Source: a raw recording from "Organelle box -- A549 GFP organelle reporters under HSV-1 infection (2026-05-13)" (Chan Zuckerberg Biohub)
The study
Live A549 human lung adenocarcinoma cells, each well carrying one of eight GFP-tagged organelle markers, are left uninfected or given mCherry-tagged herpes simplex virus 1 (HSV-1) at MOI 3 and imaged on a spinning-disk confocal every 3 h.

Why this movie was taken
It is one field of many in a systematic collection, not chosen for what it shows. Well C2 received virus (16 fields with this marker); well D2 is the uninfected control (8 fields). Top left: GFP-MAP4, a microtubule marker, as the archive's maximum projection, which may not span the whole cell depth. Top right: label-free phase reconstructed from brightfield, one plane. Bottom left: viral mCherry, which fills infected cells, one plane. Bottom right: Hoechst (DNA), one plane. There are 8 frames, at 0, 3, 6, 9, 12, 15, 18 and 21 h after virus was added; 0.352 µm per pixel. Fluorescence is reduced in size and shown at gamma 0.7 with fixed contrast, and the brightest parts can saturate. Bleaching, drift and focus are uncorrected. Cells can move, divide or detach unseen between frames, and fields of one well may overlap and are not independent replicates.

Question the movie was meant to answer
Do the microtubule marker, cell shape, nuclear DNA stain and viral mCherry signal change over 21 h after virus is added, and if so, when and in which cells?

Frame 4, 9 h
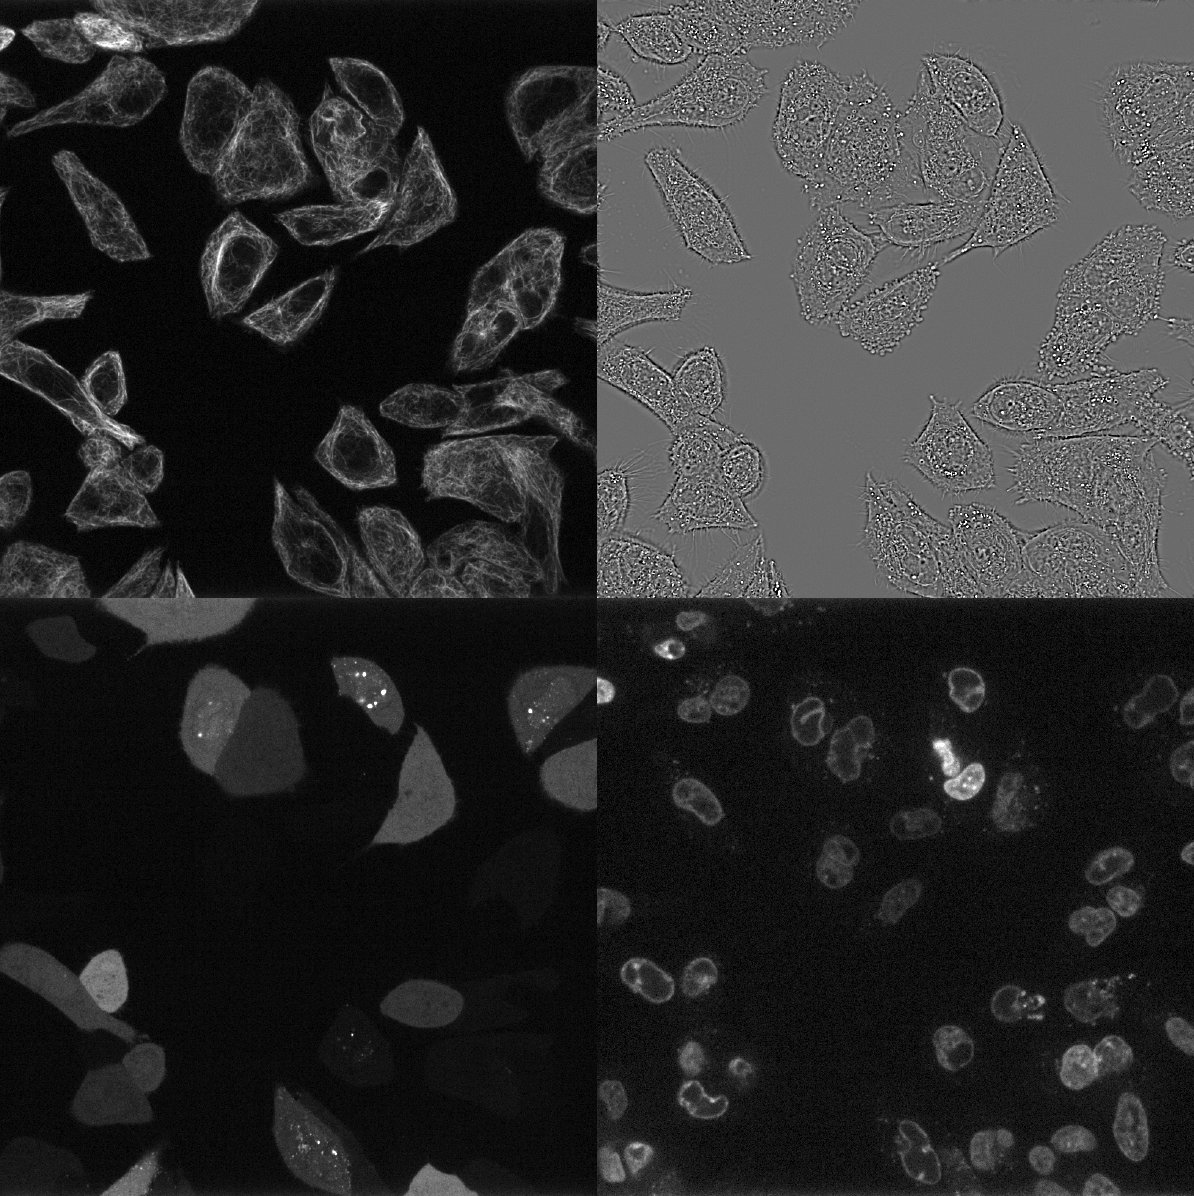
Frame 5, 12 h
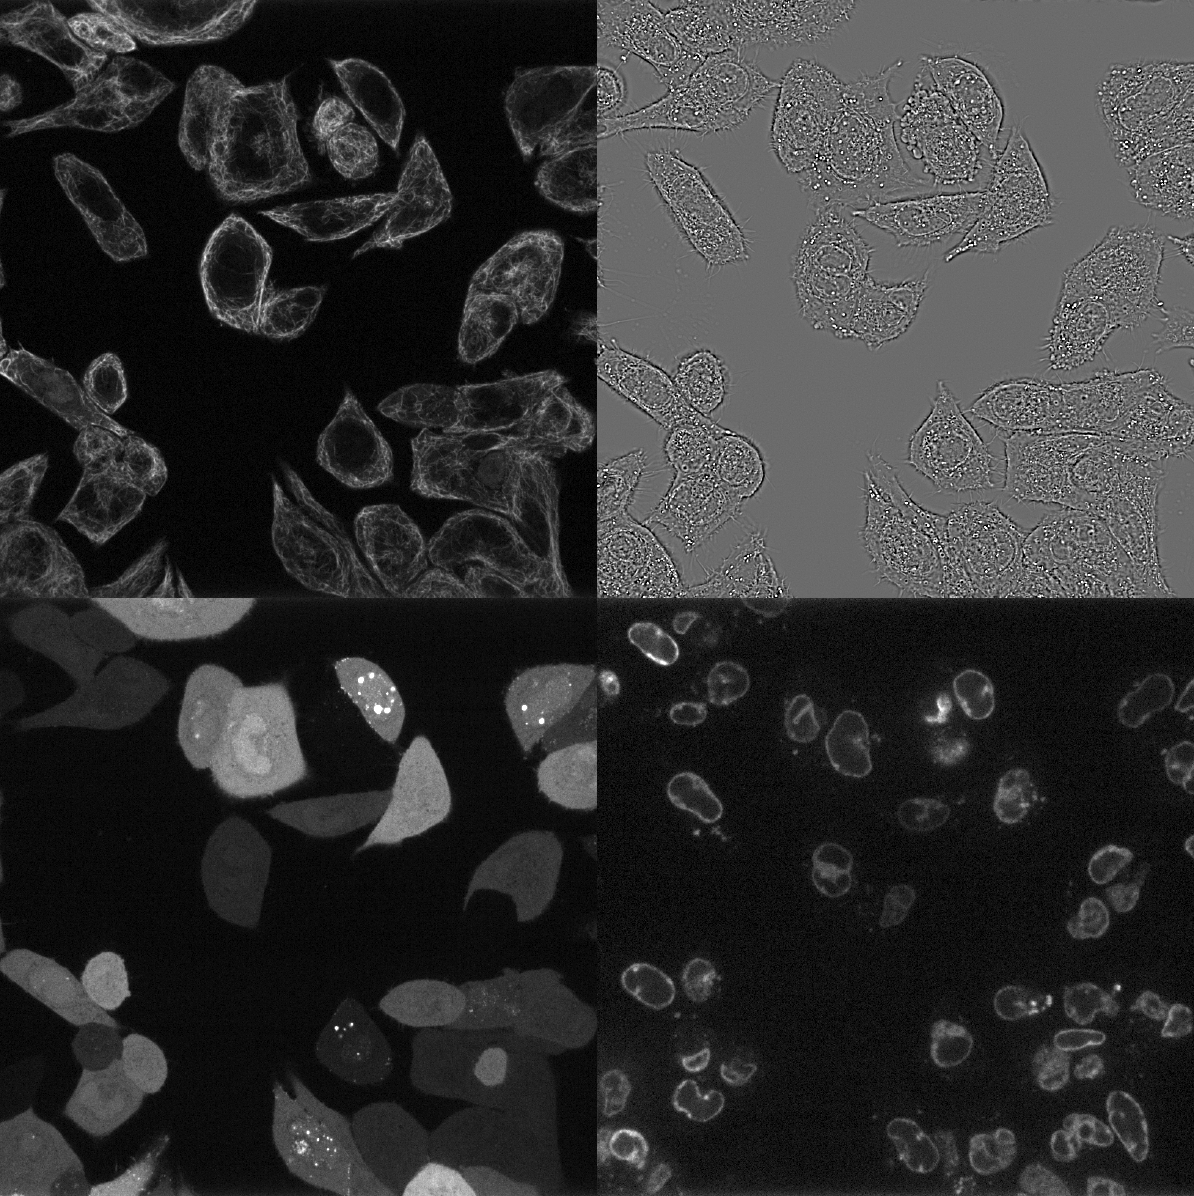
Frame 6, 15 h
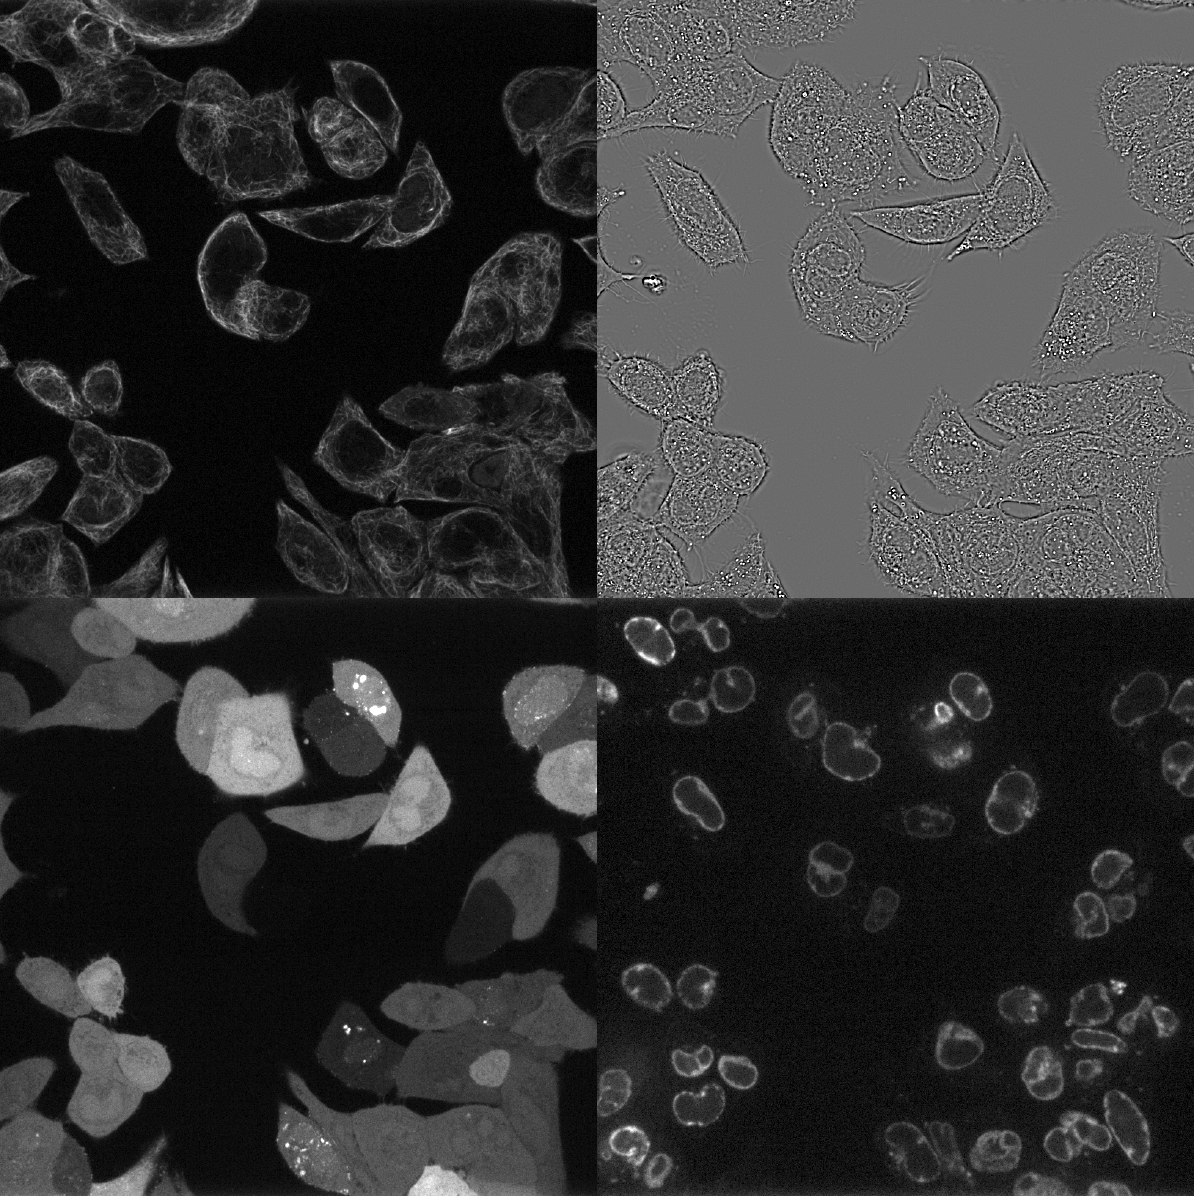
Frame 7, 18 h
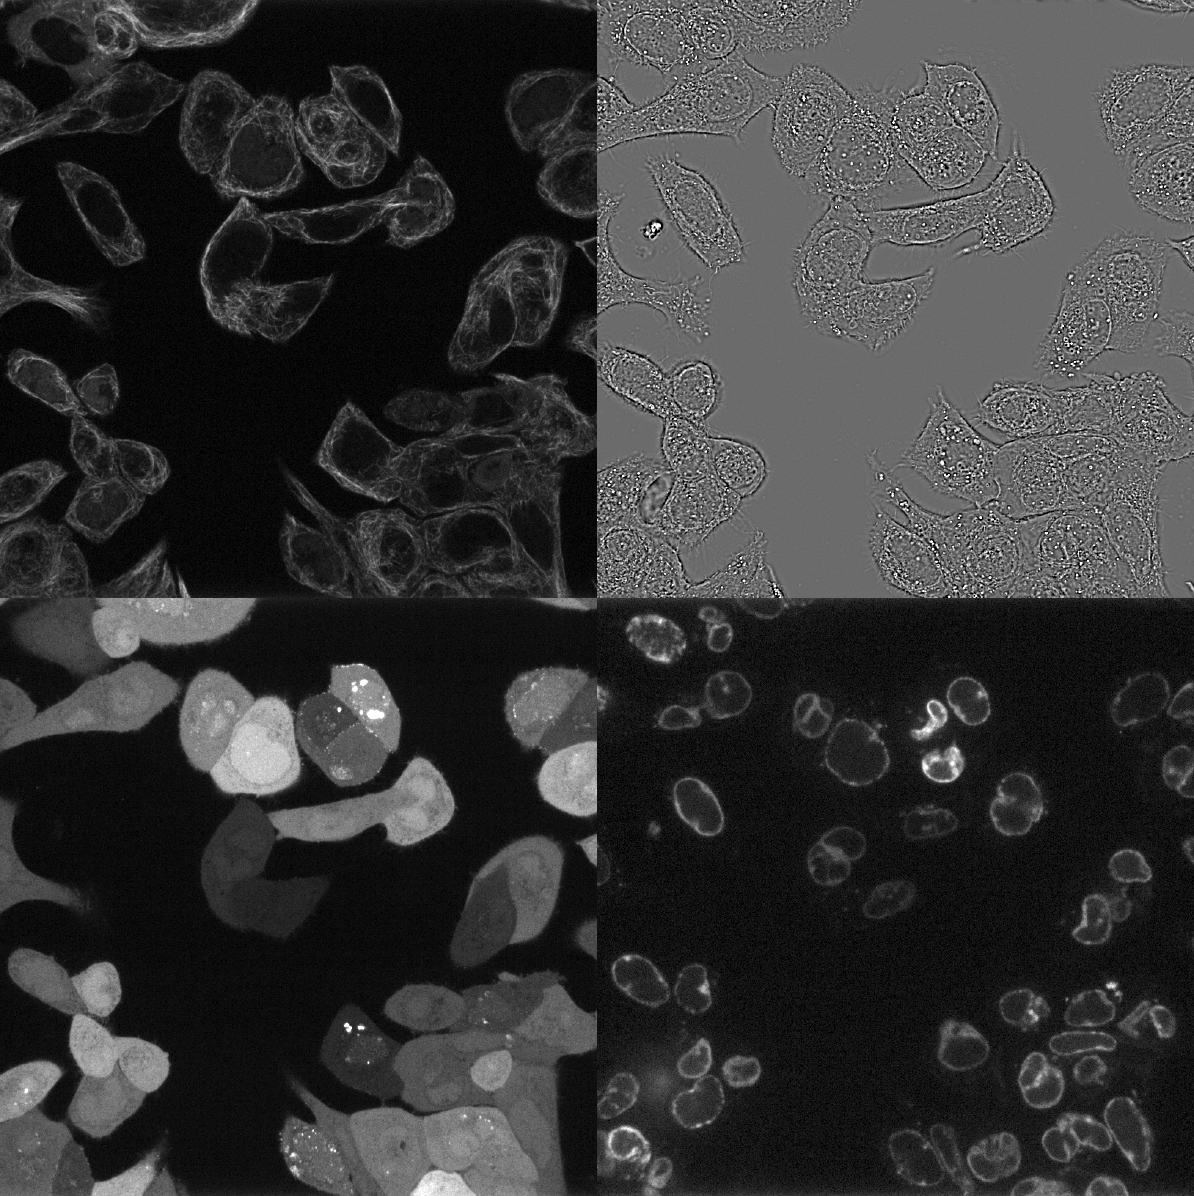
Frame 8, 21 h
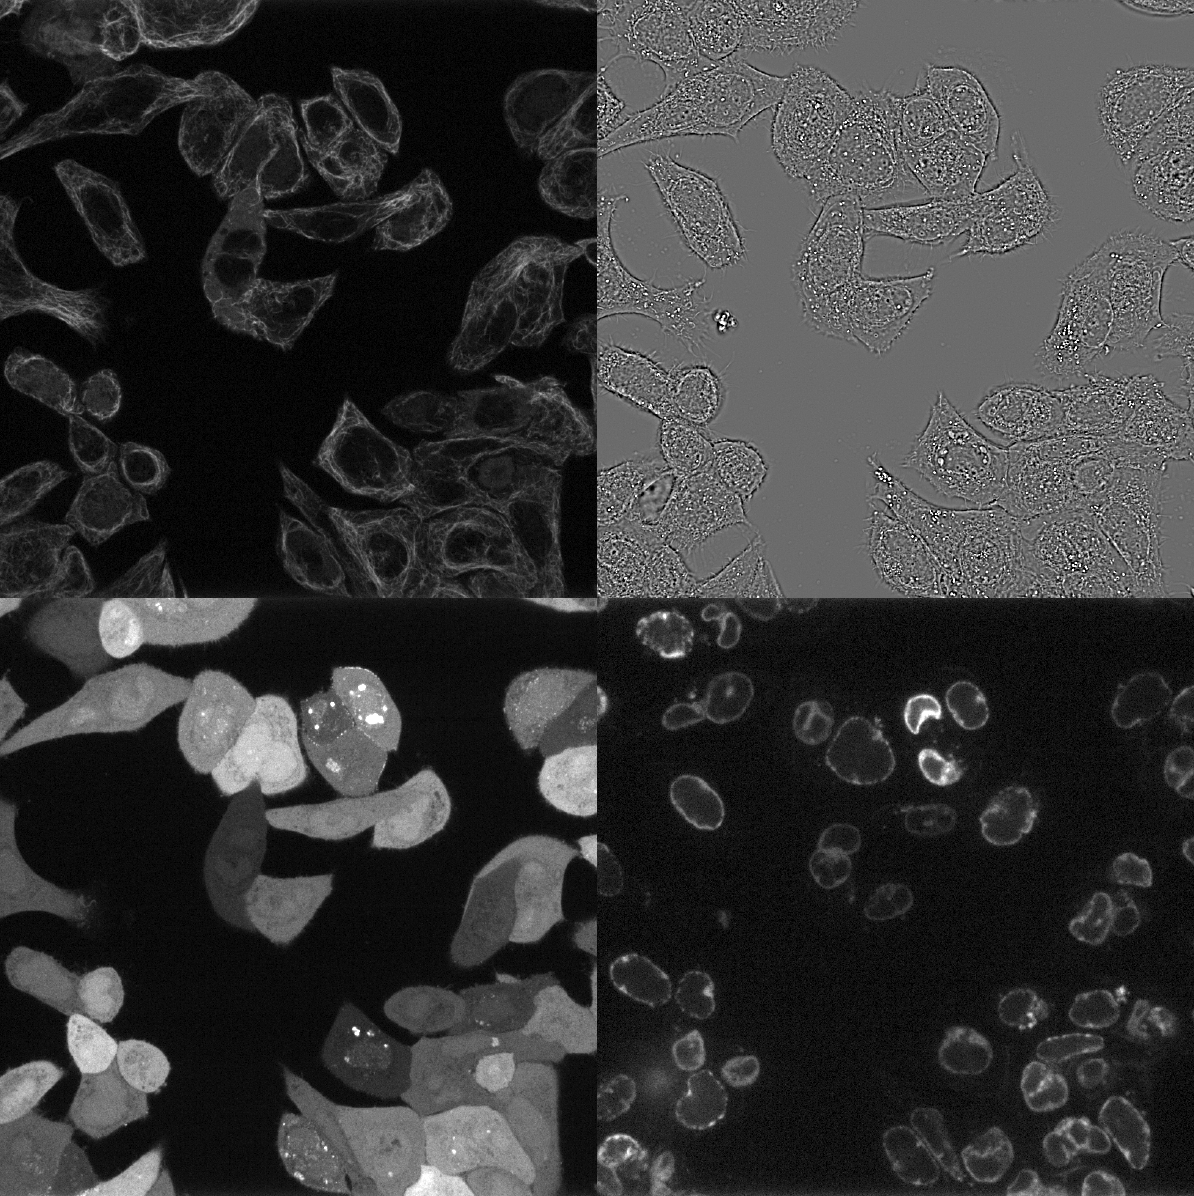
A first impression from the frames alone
A cell reorganises its chromatin like infected cells but never shows viral mCherry. Seen: this cell gains a mild Hoechst rim at 9 h and a strong rim around a paler interior from 12 h to 21 h. Its nucleus swells and it keeps an elongated, MAP4-filamentous body, while mCherry stays at background. Established: HSV-1 replication compartments displace host chromatin to the nuclear edge. Inference: the virus may be remodelling the nucleus without visible reporter, because the reporter gene was lost or silenced, or because infection stalled before the reporter stage. If so, mCherry undercounts infection across this collection.

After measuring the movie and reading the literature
One herpes-like nucleus with no viral red signal
In a dish given red-tagged herpes virus, one cell pushed its DNA to the edge of its nucleus just as the red infected cells did, yet showed no red up to 21 hours, so it was probably infected without making the tag.

What cannot be tested here comes first: no viral protein, viral DNA or stock genotype was imaged. That this cell is infected is an inference, and why it lacks mCherry is unknown.

As herpes simplex virus 1 copies its genome, its replication compartments push host chromatin into a shell under the nuclear envelope (PMC6832731). In this well, by 21 h, 50 of 105 segmented nuclei have a rim at least twice as bright as the core, while uninfected nuclei stay diffuse.

One isolated, elongated cell goes through the same change. Its rim/core ratio climbs from 1.3 at 6 h to 2.0 at 9 h, 3.3 at 12 h and 4.4-4.6 at 18-21 h, and its nuclear section grows by about 40%. Total Hoechst is steady from 12 h. Its microtubules and outline stay intact. Its mCherry equals the cell-free background beside it. A stricter haze correction leaves a small excess at 9-12 h, 0.43-0.50 units, close to the 0.28-0.49 that uninfected cells show, against a median near 300 in segmented positive nuclei. The observation stands.

Could it simply be early? I followed ten other nuclei that had weak rims and little or no mCherry. This corrected my first view: a mild rim can precede visible reporter. But all ten were visibly red by the next frame. The focal cell stayed dark for 12 h. In four infected fields it is the only dark nucleus among 45-50 strongly rimmed ones per frame. Three further infected fields gave no repeat.

Could processing have made it? Hoechst and mCherry are single slices, so projection does not enter; only MAP4 is projected, and the claim does not need it. Gamma, fixed contrast and a dark cut-off cannot hide cells with hundreds of units, and faint positives are visible at the same scale. A plane mismatch between channels is unlikely but not measured. Three-hour sampling could hide a brief flash, not stable mCherry.

I conclude that the cell is probably infected without visible reporter (about 0.8). The ordinary cause would be a non-fluorescent virion: fluorescent HSV constructs have reverted in culture (PMC5977239). Silencing, known for KSHV (PMC4234296), and a late block remain open. 'Stalled before the reporter stage' fits poorly, since the nucleus looks fully remodelled.

The claim that mCherry undercounts infection 'across this collection' is not supported. The count is 1 of 50 strongly rimmed nuclei at 21 h in one well (95% interval 0.05-10.6%). What is left as new is one live example. ICP8 or ICP4 staining and a dark-plaque count would decide it.

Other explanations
1. Late switch-on after 21 h, or a block between replication and reporter expression: about 0.1. The mild rim CAN precede visible mCherry (two nuclei at grey 11-12 with ratio 1.6 at 9 h), but by no more than 3 h in the 10 followed; here at least 12 h. The promoter is not given in the record, so a true-late reporter cannot be excluded.
2. Stall before replication (first reader's option): about 0.03; the nucleus looks fully remodelled, and margination accompanies replication-compartment growth.
3. Stress, early apoptosis, dye or light damage without infection: about 0.08. Against: absent in two control fields with the same dye; swelling not shrinkage; stable for 9 h. Limit: only two control fields, and infected wells may carry extra stress.
4. Bystander effect: about 0.03. Many dark nuclei in infected fields have diffuse chromatin (median ratio 1.0-1.1 at 6-15 h), including one long-dark rounded cell in C_2_14 without a clear shell. The mildly rimmed dark ones followed all turned red.
5. mCherry in another plane: about 0.03. Nucleus sharp; mCherry fills cells; no raised outline. That Hoechst and mCherry share a z position is assumed.
6. Display, clipping, bleaching, tracking: about 0.02. Mean projection or averaging cannot be the cause: see full report.

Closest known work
NEAREST: PMC5977239 (opened in passages): some earlier fluorescent HSV constructs reverted to non-fluorescent virus, likely by competition from non-fluorescent mutants arising in culture. Same: supplies the probable cause. Differs: virus-stock level and capsid fusions; no live single cell with a remodelled nucleus. What is left as new is only that single-cell picture.
PMC4234296 (opened in passages): silenced KSHV-encoded GFP is an unreliable infection marker. Same idea; latent gammaherpesvirus in long culture, not acute HSV-1.
PMC6832731 (opened in passages): HSV-1 compartment growth displaces chromatin to the periphery; nuclear swelling treated. Same nuclear phenotype; reporter-dark cells not addressed in passages read.
PMC5977213 (opened in passage): fluorescent-cassette HSV-1 in competition with unmarked parent gave 70% non-fluorescent progeny; deliberate mixture.
PMC5138200 (opened in passages): the number of genomes initiating expression per cell is limited; no dark cells in passages read.
PMC7948757 (opened) and PMC10901367 (opened): dual-reporter HSV-1; passages read do not report rimmed reporter-dark cells.
PMC5161387 (word search only, no match). PMC5378911 (abstract only): HSV-1 chromatin margination.

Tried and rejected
Grey <22 as 'dark' included cells turning on; <14 was used for counts (controls' 99th percentile 10-12). Ratio >1.3 gave false positives in controls; ≥2 was used. My first draft said the reporter always comes with or before the rim; following weak-rim nuclei showed that a mild rim can come up to 3 h earlier, so this is withdrawn and only the ≥2 statement is kept. The ratio ≥2 filter itself drops the focal cell at 9 h (1.99). A wide mCherry ring (30-45 px) caught a bright neighbour (22.6) and was discarded. Cell masks merged at 0-6 h (6 h ring excess +0.44 is from a merged mask) and, in a check, at 15 h; the control value +0.94 had almost no background pixels. Several of the 10 trajectories in a check have gaps in nearest-nucleus matching and rest on the image strips. Segmentation misses crowded nuclei, so counts are nucleus-frames. 12 of 16 infected and 6 of 8 control fields were not opened; fields may overlap.

